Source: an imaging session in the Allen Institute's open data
# A few degrees of gaze shift which V1 cells answer a familiar picture

About eighteen minutes into its task, a mouse was watching the same photograph flash over and over when its eye jumped roughly seven degrees sideways and stayed there for six seconds. In its primary visual cortex (V1), six cells that had been answering the picture fell nearly silent, and 25 others lit up. Then the eye jumped back, and the original cells resumed. The picture had not changed.

That episode, during which the mouse also slowed, is an extreme case of something that held throughout its work. After long training, each picture was carried by about a dozen strongly responding cells in the imaged patch, and how hard each fired depended more on eye position than on running or pupil size. The surrounding tissue was quietest when the eye sat near its usual position, and grew more active for several seconds when it moved away.

## The circuit and the experiment

Excitatory neurons in layer 2/3 of V1 combine visual input from layer 4 with local excitation, strong inhibition and signals about the animal's state. They pass the result to higher visual areas. Each looks at a limited region of the retina, so every eye movement changes the part of a picture it receives.

This Allen Institute recording followed 498 such neurons for 75 minutes, 175 µm deep in a patch about 350 by 400 µm, in one adult female mouse. The cells made GCaMP6s, a slow calcium indicator that brightens after spikes. Firing is inferred from that brightening, and single spikes are often missed. The neuropil, the mesh of axons and dendrites between the cell bodies, gives a second, pooled measure of local activity.

The head-fixed mouse ran on a disc while one of eight photographs flashed for 250 ms every 750 ms. Licking when the picture changed earned water. The mouse had seen these pictures in 23 earlier sessions, but this was the first in which flashes were occasionally omitted. It worked for 55 minutes, catching 122 of 207 changes (59%) and licking at about 10% of repeats, and then stopped. Five minutes of grey screen came before and after the task, and ten repeats of a 30-second film ended the session.

All measurements below come from this one session. Gaze angles rest on an assumed eye geometry and could be off by about a third.

## A fifth of the cells carry the pictures

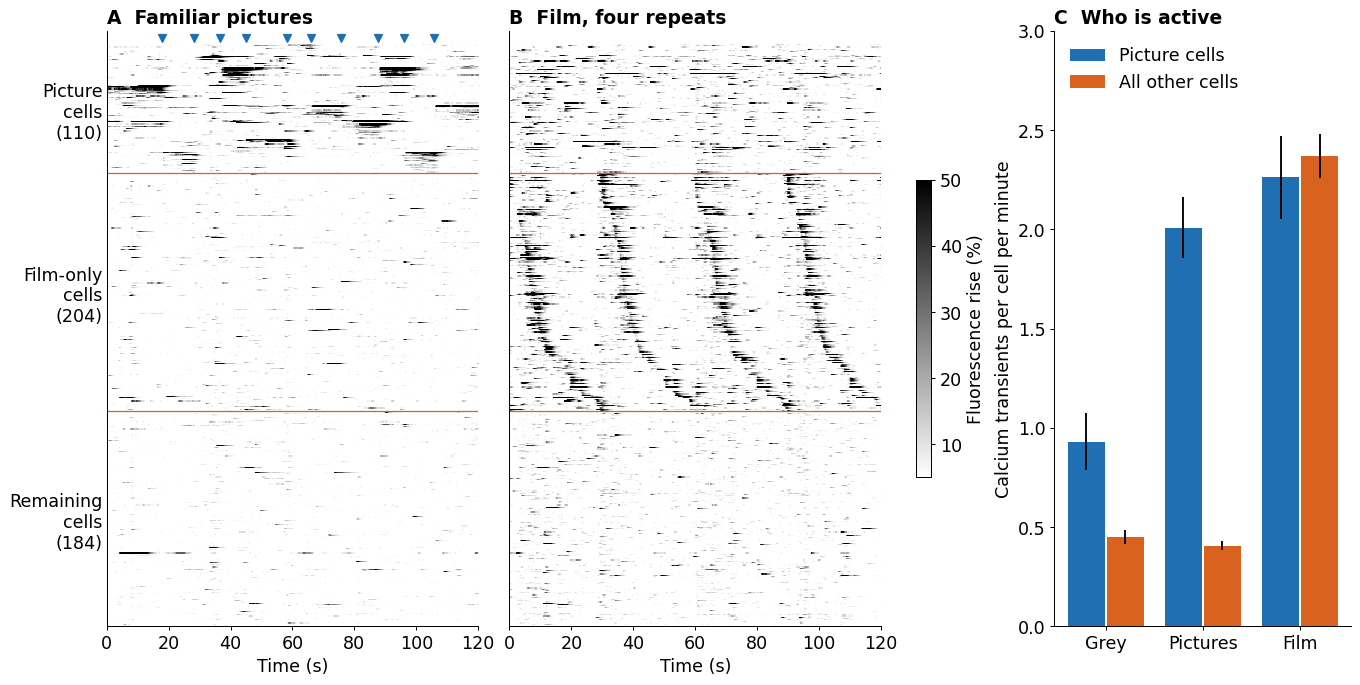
*The same cells, in the same order, during two minutes of the task (A; triangles mark picture changes) and of the film (B). C shows mean activity with standard errors.*

Only 110 cells (22%) were clear "picture cells", meaning that their best picture reliably held their fluorescence at least 5% above its level for a typical picture. Each picture had between 9 and 18 of them, scattered across the patch without clustering. For 82 of the 110, the second-best picture gave less than half the response of the best. Just 15 cells supplied half of the group's selective signal.

The other 388 cells were no more active during the task than on a blank screen: 0.41 calcium transients per minute, against 0.45. Yet they were capable of much more. The film raised their rate nearly sixfold, to 2.4 per minute, level with the picture cells. The difference remained at matched running speed. On the grey screen just before the film, with the mouse running and its pupil almost as wide, they stayed near their task rate.

In all, 264 cells (53%) responded strongly and repeatably to the film. Sixty were also picture cells, where chance predicts 58, so the picture cells were not simply the most visually responsive neurons. Another 184 cells responded strongly to neither stimulus. Most showed faint preferences, some of which may be light from the surrounding neuropil. Cells that never fired would have been missed altogether.

Other work with this task found that familiar pictures recruit fewer and more selective excitatory cells than novel ones (Garrett and colleagues, eLife, 2020). Familiarity may therefore explain some of the silence. But the film also moves and offers far more varied features, and this comparison cannot separate those causes.

## Eye position shifts which cells answer

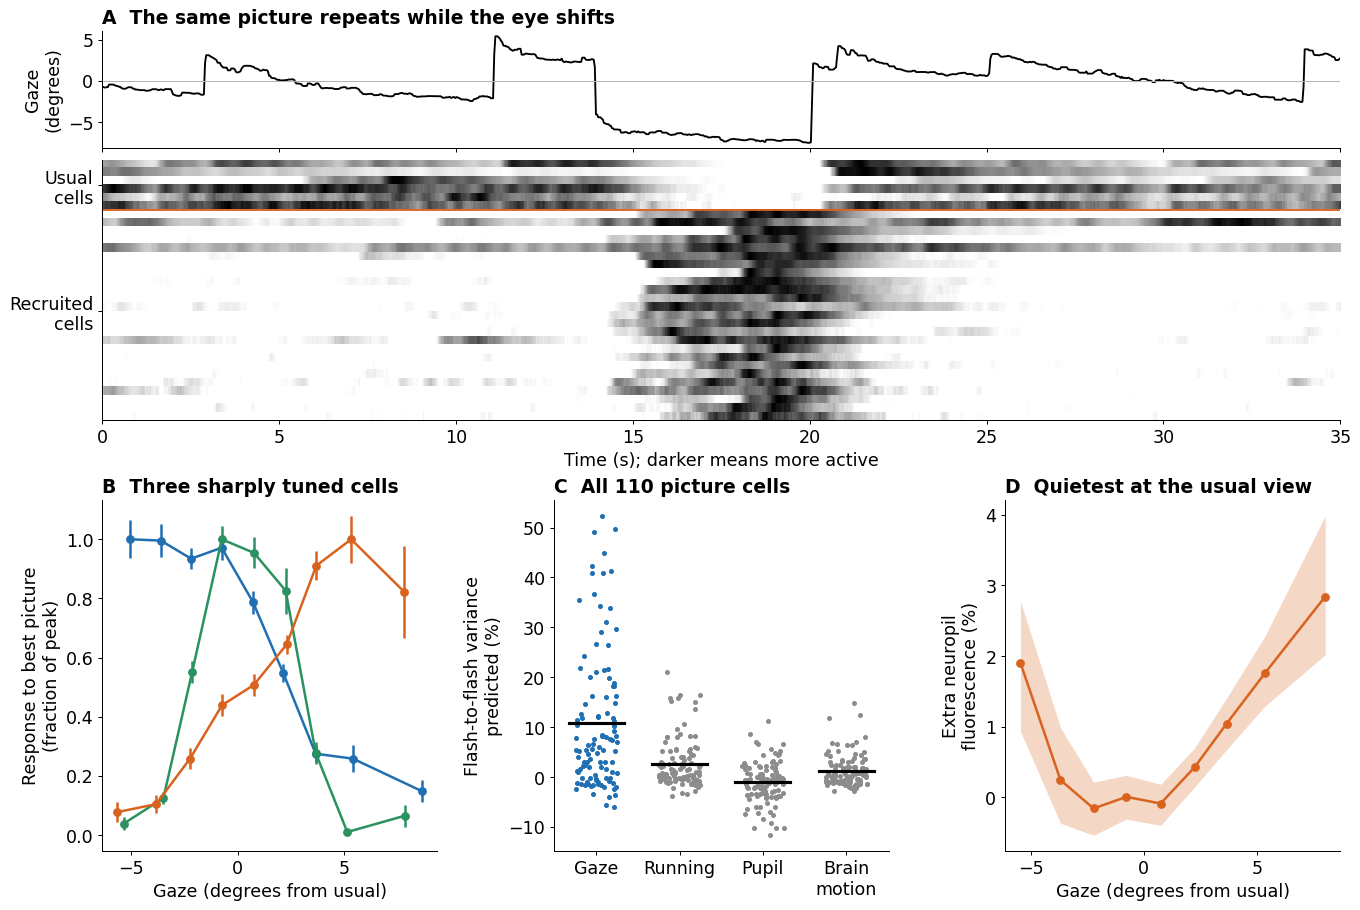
*A shows the opening episode, with each cell scaled separately. B shows three strong examples of gaze dependence. In C each dot is a cell and bars are means. The band in D is a 95% interval.*

The eye moved in a sawtooth. It jumped sideways about eight times a minute, typically by 5 to 6 degrees and three times out of four in the same direction, then drifted back. Nine flashes in ten arrived with gaze inside a range only about 10 degrees wide.

That small range mattered to 77 of the 110 picture cells. Across three gaze zones, centred about 4 degrees to one side, on the usual position and 5 degrees to the other side, the median such cell gave only about a fifth as much selective response in its worst zone as in its best. The cells divided the range between them: 23 preferred one side, 24 the middle and 30 the other side.

On trials set aside for testing, gaze predicted on average 11% of a picture cell's flash-to-flash variance: 7% in the median cell, and up to 52%. Running, which seldom stopped for long, predicted 3%, brain motion no more than that, and pupil size nothing. Most of the variance, which includes measurement noise, remained unexplained.

The likely mechanism is simple: an eye movement slides an edge or texture into or out of a cell's receptive field. A signal reporting eye position itself should act alike on all pictures. Among 63 cells that also answered a second picture, gaze pushed both responses the same way in only 60%, against about 80% for one picture on separate trials. Much of the effect therefore seems to depend on the picture, though such a signal may contribute. The 25 cells of the opening episode likewise needed both conditions. On other occasions when that picture met that gaze, they were about three times as active as with the eye centred, whereas other pictures at that gaze did little.

Gaze also shaped which cells fluctuated together. Across all pairs, flash-to-flash fluctuations were almost independent, with a mean correlation of 0.004. Cells preferring the same picture averaged only 0.03, but this concealed two kinds of pair. Those with similar gaze preferences correlated at +0.16, and those with opposite preferences at −0.08. Allowing for gaze cut the share of clearly opposed pairs from 14% to 4%, while leaving a small positive average. Groups that look like competing assemblies can thus arise from a moving eye, without any need for the cells to inhibit each other.

## The neuropil is quietest near the usual view

If eye movements merely exchanged one set of features for another, total activity averaged over eight pictures should be roughly flat across gaze. Instead the neuropil formed a valley, with its floor near the usual eye position (panel D above).

When gaze lay more than 4.5 degrees to either side, as on 15% of flashes, the neuropil was about 2% brighter than with the eye centred. For scale, an ordinary flash raises it by 1.5% at its peak. The early rise, while the picture was on, also grew, from 0.7% to 1.5% on one side and 1.2% on the other. The extra brightness appeared in 15 of the 16 combinations of picture and side. The number of cells producing a transient on each flash rose from 4.4 to about 6.1, and most of the newcomers came from the normally quiet majority.

The extra brightness survived allowance for running, pupil size, licking, eyelid opening, brain motion and time in the session. But on the side where jumps usually landed, those factors accounted for most of the growth in the flash response and at least half of the extra cells. With the same allowance, the summed firing of cell bodies rose reliably only on the opposite side, by roughly a quarter. No consistent valley appeared during the short periods of grey screen.

Part of the valley comes from the jumps themselves. A jump briefly brightened the neuropil by about 2.3%, even on the grey screen, and V1 is known to receive a non-visual signal from the thalamus during such movements (Miura and Scanziani, Nature, 2022). At equal times after a jump, off-centre gaze still gave the brighter neuropil, but the excess faded. It was about 2 to 4% between one and five seconds after the jump, and under 1% beyond eight seconds. Distance from where the eye had been over the past 10 to 30 seconds predicted brightness at least as well as distance from its usual position.

The simplest guess is that the circuit adapts over seconds to the current view, and that a displaced picture reaches fresher inputs. Learning could add to this. Days of passive exposure to a stimulus are known to strengthen the responses of somatostatin-expressing inhibitory neurons to it (reviewed by Montgomery and colleagues, Frontiers in Neural Circuits, 2022), and such inhibition might fit the retinal pattern seen most often. Unfamiliar pictures would be the test: adaptation predicts a valley for them too, and learned inhibition does not.

## Cells take turns, and the last fall quiet when the mouse brakes

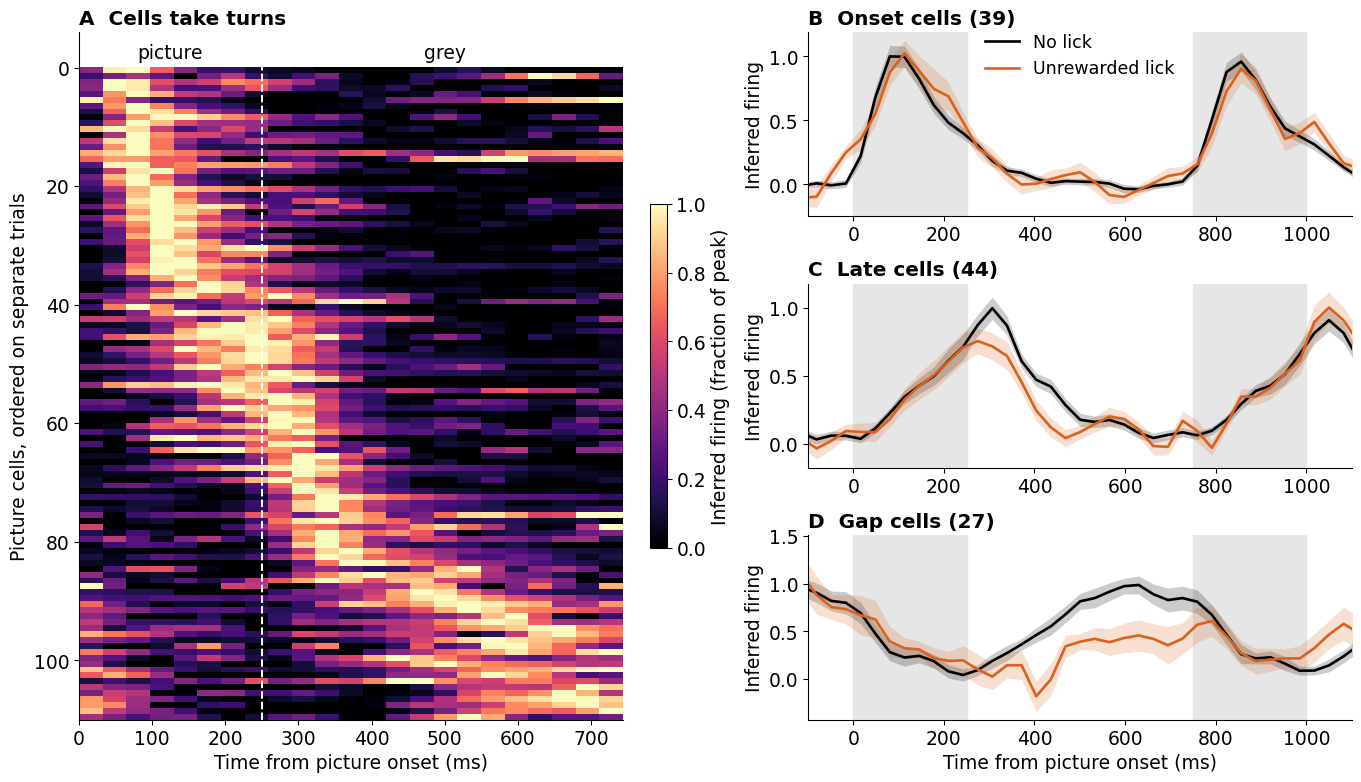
*A shows each cell's response to its best picture. B to D compare repeated pictures that did and did not draw a mistaken lick, for which the mouse first braked. Grey bars mark pictures.*

The picture cells did not fire together. Their peaks spread over the whole 750 ms cycle, and 80% kept their timing to within about 65 ms on separate trials. The sequence is continuous but can be cut into three parts. Thirty-nine onset cells peaked near 100 ms. Forty-four late cells peaked near 300 ms, around the time the picture vanished. Twenty-seven gap cells peaked near 560 ms, when the screen had long been grey, yet they too depended on which picture had been shown.

Only the onset cells typically favoured a newly changed picture, responding about 1.3 times as strongly as to a repeat. The median late cell gave 0.7 times its repeat response. For many of the cells carrying these overlearned pictures, repetition brought no fading.

The end of the sequence depended on what the mouse did. To respond, it braked so hard that the disc turned backwards, and it licked about half a second after picture onset. On 203 mistaken licks at an unchanged picture, onset cells responded normally and late cells kept 85% of their response, but gap cells kept only 41%. Of the 27 gap cells, 23 were reduced. Real changes, though fewer, showed the same pattern: gap cells gave 92% of their usual response when the mouse missed the change and 12% when it caught it.

Neither water nor the lick itself was needed. On 78 flashes the mouse braked but did not lick, and gap cells again kept only about 40% of their response. The effect goes with the abrupt stop, or with the impulse to respond that lies behind it.

Gap firing may be a rebound from picture-specific inhibition, or a response to an afterimage. It could in principle hold the last picture for comparison with the next, but nothing here shows that the mouse used it. Its interruption may reflect the loss of running-related excitation as the animal brakes. Braking also shifted the brain by 3 to 4 µm, so some contribution from movement of the tissue cannot be excluded.

## The cells identify pictures that the mouse misses

Despite its sparseness and its sensitivity to gaze, the population identified the picture on 98% of single flashes while the mouse ran and worked, using only activity up to about 350 ms after onset. It identified the new picture on all 122 caught changes and on 83 of the 85 missed ones. The neuropil's response to a change was two to three times its response to a repeat, and for a given picture it did not differ reliably between catches and misses. The code did falter during an 85-second pause in running, spent mostly on one picture. The eye then sat about 7 degrees off-centre with its lids narrowed, and identification fell below half.

The mouse was much less even-handed than the cells. It caught 79 to 89% of changes to four of the pictures and only 24 to 46% of changes to the other four. The easy pictures did not drive this patch detectably harder. The failure probably lies in how later circuits compare pictures and commit to a lick, or in parts of the visual field that this patch does not cover.

Gaze did predict success. With the eye more than 2 degrees to the side where its jumps usually landed, the mouse caught 35% of changes (19 of 54), against 67% otherwise. The link survived allowance for picture, running, pupil size and time since the last reward, although how recently the eye had jumped explained part of it. It was an unplanned observation and held for one side only. A displaced view may suit a learned readout poorly, or the eye may simply betray distraction.

## At rest, the picture's ending becomes the main event

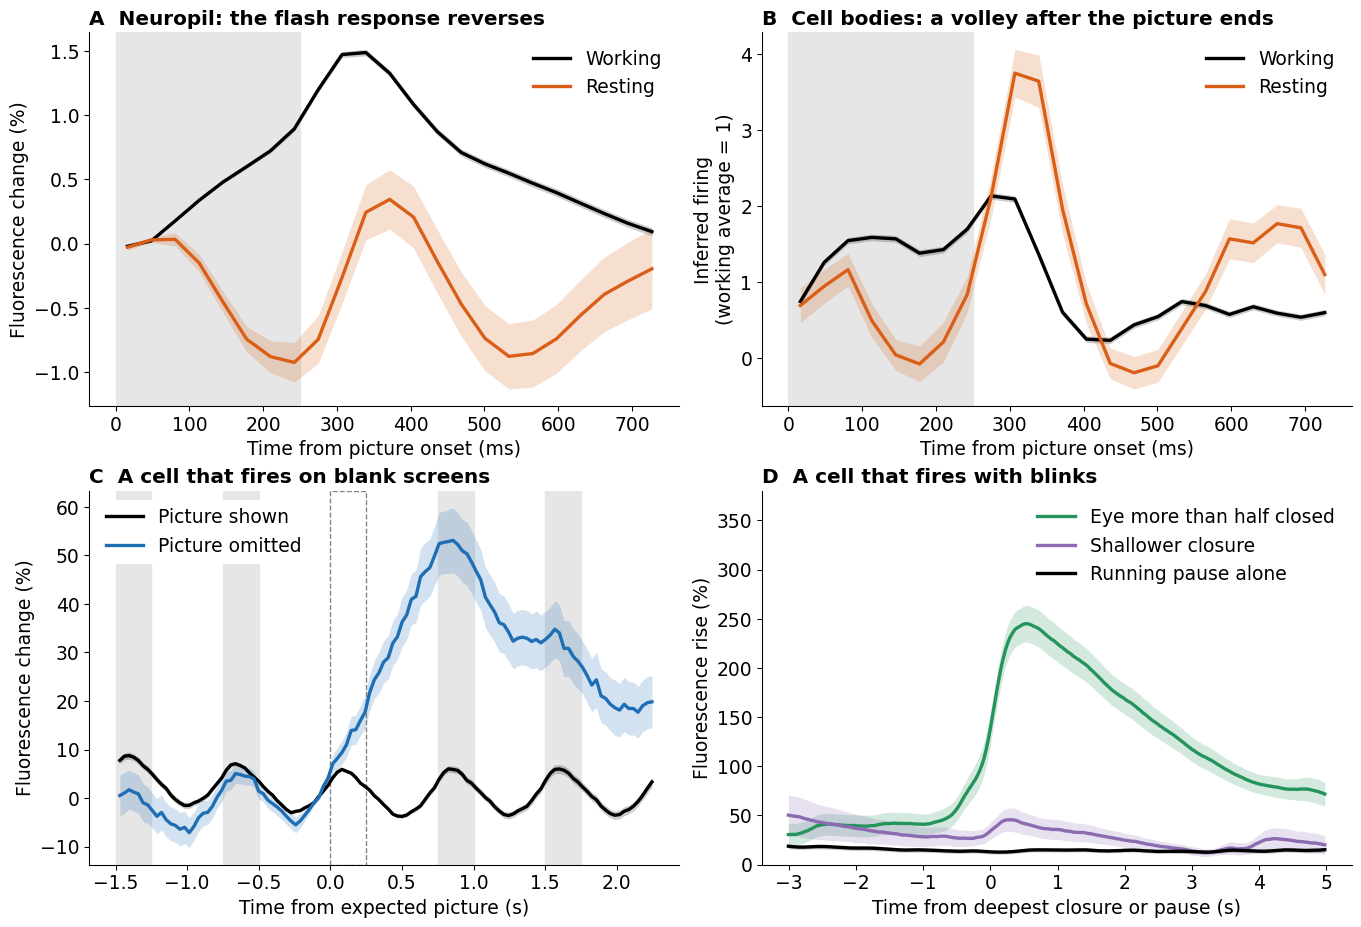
*A and B compare repeated flashes during work and rest. C and D show two unusual cells. Grey bars mark pictures, and bands are standard errors.*

Soon after its last reward the mouse gave up, missing the final 26 changes. For two and a half minutes it sat still, with its pupil a quarter narrower, while the flashes continued. The circuit's response changed shape.

During work, the neuropil brightened by 0.8% while a picture was on. At rest it dimmed by 0.9%. The cell bodies gave a brief onset response, fell quiet, and then fired a volley 60 to 90 ms after the picture ended, nearly twice as high as their working peak. A weaker wave followed about a third of a second later. Neuropil fluctuations between 0.5 and 4.5 Hz, apart from the flash rhythm, had almost five times their working power.

Activity also became less specific. The quiet majority more than doubled its rate of transients, while the median picture cell kept only about a third of its selective response. Gaze alone would have left it 94%. Identification of the picture fell from 98% to 73%.

Standing still was not sufficient for the reversal. In the earlier pause, when the mouse stopped running but kept licking, pictures still brightened the neuropil, although its pupil and lids were just as narrow. The usual response also returned during brief bouts of running after the rest, which argues against slow drift in the recording.

Familiar stimuli are known to evoke oscillations near 5 Hz in mouse V1, along with reduced firing at stimulus onset (Gao, Lim and Chubykin, Journal of Neuroscience, 2021). The resting pattern may be a slower relative, in which disengagement lets each flash trigger inhibition and then a synchronous rebound through the loop between thalamus and cortex. That is a guess from a single episode, during which the eyelids were also partly lowered.

## Two cells that report something else

Omitted flashes drew no population response, and the mouse did not lick at them, although it licked at a third of the pictures that came next. One cell was a striking exception. It brightened by 42% on average during an omission, about four times as much as any other cell, and looked like a detector of broken expectations.

Its behaviour elsewhere suggests a plainer account. It tended to fire in the ordinary grey gaps too, until the next picture shut it off. On the long grey screens, where no flash was due, its fluorescence stood 114% above baseline when the mouse ran and 18% when it was still. Running during the film left it at 1%. The cell is probably excited by locomotion and inhibited by visual contrast, so that an omission simply lets it carry on. Electrical recordings in this task have similarly found that firing in visual cortex ramps through omissions without interruption (Nitzan and Buzsáki, Science Advances, 2025).

The second cell responded strongly to neither pictures nor film, yet it produced very large bursts. About two thirds of them came with blinks, in which the eye typically closed to less than a third of its usual opening and recovered within about a second. The cell burst on 56 of the 63 occasions when the eye more than half closed (89%), and on average its fluorescence roughly tripled. It burst on only 4 of 19 shallower closures and at 8% of random moments. Blinks drove it during pictures, film and grey screen alike. The mouse usually stopped running when it blinked, but only 6% of other running pauses brought a burst. No other cell came close.

The need for a deep closure suggests a visual cause: the cell may answer the sudden darkening as the lid, or a grooming paw, covers the pupil. It could also receive input about facial movement. In either case, a neuron that seemed indifferent to the experiment was closely following something the animal itself did.

